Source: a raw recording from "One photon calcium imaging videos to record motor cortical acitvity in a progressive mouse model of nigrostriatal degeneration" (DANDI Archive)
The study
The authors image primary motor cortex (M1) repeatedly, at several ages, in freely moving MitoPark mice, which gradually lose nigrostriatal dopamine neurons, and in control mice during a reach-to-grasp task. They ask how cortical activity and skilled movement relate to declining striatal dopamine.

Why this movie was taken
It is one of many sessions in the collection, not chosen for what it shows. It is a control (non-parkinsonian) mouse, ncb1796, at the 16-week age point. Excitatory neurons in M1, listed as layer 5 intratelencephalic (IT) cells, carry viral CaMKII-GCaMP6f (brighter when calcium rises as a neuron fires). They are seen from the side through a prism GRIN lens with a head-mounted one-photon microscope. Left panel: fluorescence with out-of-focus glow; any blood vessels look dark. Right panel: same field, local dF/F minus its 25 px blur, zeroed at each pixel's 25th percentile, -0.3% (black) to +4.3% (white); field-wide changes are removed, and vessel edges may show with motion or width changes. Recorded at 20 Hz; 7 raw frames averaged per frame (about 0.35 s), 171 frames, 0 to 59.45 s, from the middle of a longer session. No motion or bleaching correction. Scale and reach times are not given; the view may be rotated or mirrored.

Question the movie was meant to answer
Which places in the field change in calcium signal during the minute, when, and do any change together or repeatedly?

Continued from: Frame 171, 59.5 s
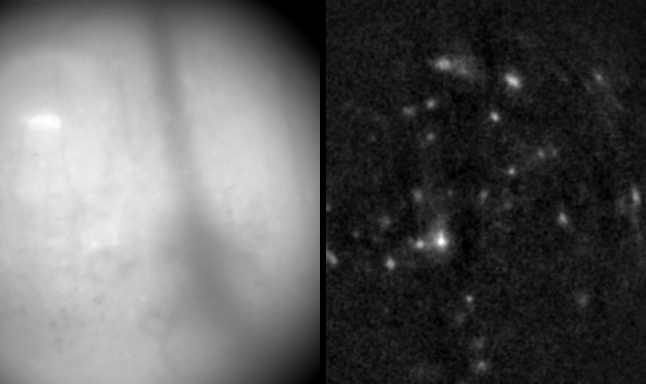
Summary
Pyramidal neurons in motor cortex fire in bursts that admit calcium, and GCaMP6f reports each burst as a fast rise and slower decay, here often halving in 1–2.5 s. For the first 30 s sparse firing passed between small, changing sets of neurons. A few somata, two with glowing processes, were active at 0 s; several distant sources, including a probable apical dendrite beyond the vessel, lit together at 0.7 s; and staggered firing among neighbours followed. A source near the presumed pia dominated at 23–24 s, and several cells rose almost together at 26.2 s. The largest event was a sustained epoch from about 33 to 43 s, when the active area stayed above twice its typical value and peaked near 40 s at about four times. Row-level neurons led, a probable apical arbor lit at 34.3 s, and a cluster beside the vessel and superficial glows joined. Activity subsided by 51.1 s, rebuilt on both sides of the vessel by 53.9 s, and ended with a very bright row-level soma at 59.5 s. Shared and recurrent input probably shape this turnover. The bright vessel band and many fine streaks follow sideways tissue shifts of a fraction of a soma width, so faint streaks are unreliable, while compact sources persist when that shift is allowed for.

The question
The movie answers much of this. Where and when is clear for compact somata: they lie mainly at row level, beside the vessel and nearer the presumed pia, and the active set differs at 0, 16.1, 32.2, 43.0 and 59.5 s. Repetition is common: about a third of the compact sources had at least two separate events, and 17 of 111 had three or more. Clear cases are the touching superficial pair (11, 26, 44 and 56 s, one member also alone), the edge source (2.4, 19, 23, 43 and 57 s), the soma between row and vessel (bursts at 5–13 s, again at 48–50 s), a row neuron (17.8 and 59.5 s) and a cell below the row (17, 20 and 51.5 s). Co-fluctuation also exceeds chance: more source pairs are strongly correlated than when their traces are shifted randomly in time, even outside the 33–43 s epoch (228 pairs against 149 expected), with no fall-off with distance. Exact same-frame onsets, at most six sources, are not clearly above chance, so a fixed ensemble or order is not shown. Reach times are missing, and one minute with residual movement and out-of-focus light limits the test.

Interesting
1. Touching sources can fire apart. At 15.7–16.1 s one soma of a touching pair was very bright while its partner stayed weaker, and in the superficial pair one member fired at 14.7 s while the other stayed dim, although they flared together at 26 and 44 s. Neighbours may share some inputs and not others. I am fairly confident of the difference, less so of the cause. Motion-corrected source extraction over the whole session, tied to reaches, would test it.

2. A beaded process appeared at 33.9 s and a tuft-like glow peaked at 34.3 s, almost 2 s after the lower nearby soma first rose but within one or two frames of its second step, and both faded before that soma. A stronger burst may have invaded the arbor, or a dendritic calcium spike may have occurred; in visual cortex, fast bursts or strong tuft input are needed for such coupling (PMC6974354). Confidence is low to moderate, since ownership is unresolved. Sparse labelling with fast two-photon imaging of soma and tuft would test it.

3. The 33–43 s epoch kept many neurons active for about ten seconds, and one row soma, with dips, from about 31 to 43 s. It survives alignment of the frames and does not follow the size of displacement, but the whole field also dimmed by about 3%, so a small focus or blood-volume change may have accompanied it. A bout of movement or reaching, or a change in arousal, could drive it. I am fairly confident of the epoch and have no evidence for its cause. Behavioural video aligned to the recording would separate these.

